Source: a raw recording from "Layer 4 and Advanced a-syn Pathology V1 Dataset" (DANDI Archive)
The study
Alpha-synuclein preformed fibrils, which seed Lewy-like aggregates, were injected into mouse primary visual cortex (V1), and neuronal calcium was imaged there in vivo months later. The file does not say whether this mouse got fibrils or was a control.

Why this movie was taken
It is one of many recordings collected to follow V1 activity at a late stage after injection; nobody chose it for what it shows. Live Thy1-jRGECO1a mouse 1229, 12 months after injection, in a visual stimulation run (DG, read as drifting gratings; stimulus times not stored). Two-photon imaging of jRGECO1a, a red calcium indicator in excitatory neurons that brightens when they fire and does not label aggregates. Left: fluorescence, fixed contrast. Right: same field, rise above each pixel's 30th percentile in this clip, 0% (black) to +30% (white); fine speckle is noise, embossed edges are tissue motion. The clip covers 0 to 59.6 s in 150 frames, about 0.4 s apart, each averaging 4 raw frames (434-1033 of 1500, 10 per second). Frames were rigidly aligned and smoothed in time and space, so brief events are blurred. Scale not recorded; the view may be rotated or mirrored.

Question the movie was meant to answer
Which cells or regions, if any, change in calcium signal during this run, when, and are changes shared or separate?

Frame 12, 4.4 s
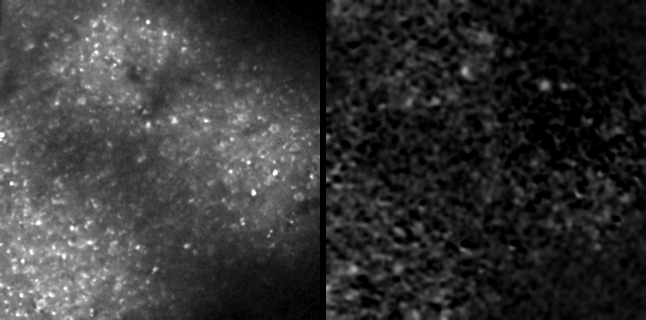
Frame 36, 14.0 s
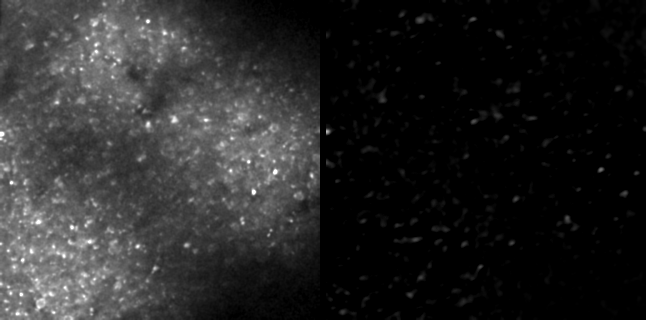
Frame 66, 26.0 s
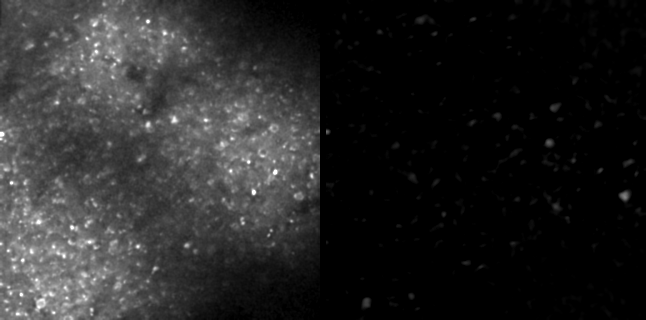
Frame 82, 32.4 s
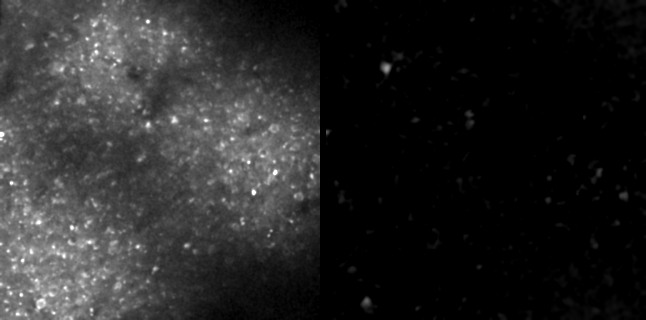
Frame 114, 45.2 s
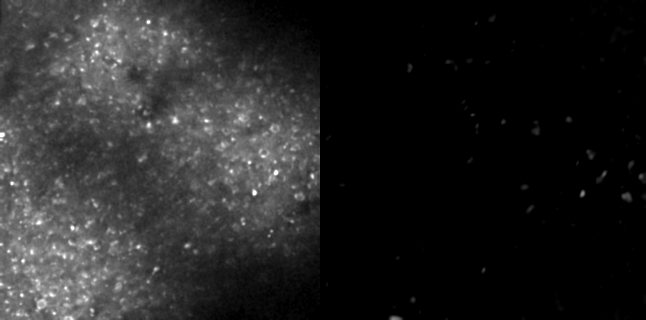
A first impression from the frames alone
Apparently independent firing shares one phase, about 2 s from the mesh peak. Seen: cells that fire while the mesh is low peak at 5.2 s (third territory), 9.2, 13.2, 17.2 and 25.2 s (edge neuron), 28.4-29.2 s (third territory) and 36.8-37.2 s (across-band pair in a silent field). Most of these lie about 0.4-1.6 s into a 4 s block, whereas mesh peaks lie mostly at 2.4-3.6 s. The summary gave this phase to the edge neuron; here several cells in different territories share it. Inference: they may form a second stimulus-locked class, for example onset against offset or grey-screen responses, instead of private spontaneous firing. Selection matters: cells are easiest to notice when the mesh is low.

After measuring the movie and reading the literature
One neuron keeps its own off-beat time
While most events in this patch of mouse visual cortex fall in one part of a repeating 4-second cycle, one edge neuron rises at its own earlier time in 13 of 14 cycles, but the other cells named with it were not shown to form a second group.

First, the limits. Stimulus times are not stored, so the deciding test, alignment to grating onset and offset, cannot be run. The clip holds only 15 cycles of a longer run.

Most of this cortex brightens and dims together about every 4 s: the field mean has its strongest frequency at 0.252 Hz and peaks near 3.2 s into each block. Grating runs 655 and 690 show a clear 4 s component, 590 a weaker one and the two spontaneous runs none. A repeating visual stimulus is the simplest cause, but this is inferred.

The first reader saw cells firing while this shared signal was low and proposed a second stimulus-locked class. The events are real and visible without background subtraction. But the choice of events favours their shared phase: when the mesh is low, 64-68% of frames already lie at 0.4-1.6 s of the cycle.

I detected events in every cell regardless of mesh level. The 195 events form one broad peak near 3.1 s, and a second mode is not needed (BIC 884 for one, 897 for two). That is the outcome the reader said would refute the idea, but the test is weak: a made-up second class of 20% of events was found in only 18 of 25 runs, and of 10% in 7 of 25. The class is not shown, rather than excluded.

One part survives. The edge neuron's largest rise falls at 0.4-1.6 s in 13 of 14 cycles; of 153 ROIs the next best reach 9. Both halves of the clip agree, it brightens as a whole soma, and local motion is under 0.6 px. Against this, the size of its 4 s rhythm alone does not survive correction for 153 ROIs (p 0.44). A second cell, (268,28), is early too but less steady, 9 of 14. Off-phase locked cells number 2 of 18 (p 0.017; 0.001-0.057 across cut-offs). Run 690 has 3 of 32, depending on the cut-off; 655 and 590 show no excess. Of the other named cells, (58,144) shifts phase between halves and the pair peaks near 2.0 and 2.8 s.

More broadly, cells keep their own phase better than shuffled events allow at 4.0 s in this run, 655 and 690; 590 is marginal and both spontaneous runs are negative. The same scans also gave chance hits at other periods, including in a spontaneous run.

So the edge neuron is probably not firing in private, but a class shared across territories is unproven. Varied timing around gratings is ordinary for V1; delayed responses are reported (PMC4537103). No source paper was found.

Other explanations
(1) A shared second stimulus-locked class, as proposed: about 20%. For: two early cells, 15 events at 1.2 s against 8 and 11 beside it, and weak power to find a class of 10-30% of events. Against: no second mode seen; 3 of the 4 listed cells are not locked early.
(2) Private spontaneous firing plus selection for every listed cell: about 12%. For: fits (58,144) and possibly the pair; the edge neuron's amplitude test fails correction (p 0.44). Against: edge neuron 13 of 14 cycles, next best ROI 9, and both halves agree.
(3) Neuropil over-subtraction making false antiphase: under 3% for the edge neuron, which shows its timing in the raw trace; true of the x1.0 phase histogram, where non-cell points also split into two phases.
(4) Motion, focus or processing: under 3%. Averaging 4 frames and 1-2-1 smoothing blur events over about 1 s but cannot give one cell its own phase.
(5) A running or pupil rhythm behind the mesh: about 5%, not measured; the 4.0 s peak in main, 655 and 690 and its lack in two spontaneous runs argue against it.

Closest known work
Nearest opened: PMC4537103 (passages): V1 neurons in awake mice show an early and a delayed response to a grating flash, the late one starting hundreds of ms later and lasting about 2 s. Same: V1 activity at two times after a grating. Differs: the same cells are preferentially reactivated, the flash is brief, no fibril model. Left as new: one cell with its own steady phase in this dataset, a small addition.
PMC6181368 (passages): Thy1-jRGECO1a V1 cells respond to drifting gratings, half-decay 110-180 ms; retina shows ON, OFF and ON-OFF cells. Same: indicator and stimulus type. Differs: no off-phase V1 class in the passages read.
PMC5519560 (passages): search opening reports V1 neuropil strongly modulated by gratings and more reliable than nearby somata. Same: shared driven background. Differs: phase classes not examined in what was read.
PMC9072422 (not opened, seen): ON and OFF neurons form domains in mouse V1. Same kind of diversity; differs because it concerns light and dark.
PMC8643497 (passages): striatal synuclein seeding raises cortical activity. Same: disease model, in vivo imaging. Differs: passages read concern whisking and spontaneous activity.
PMC7237886 and PMC7092962 (opened): the searched words found nothing relevant.

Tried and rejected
Two-peaked phase histogram after x1.0 neuropil subtraction: non-cell points do the same. Two-mode fits, then their power, which proved low. Early locking of (58,144) and the pair. Motion as the source. Finding the edge neuron again in 655: correlation peak 0.076 at a 54-px shift, too weak to trust, so not tested.

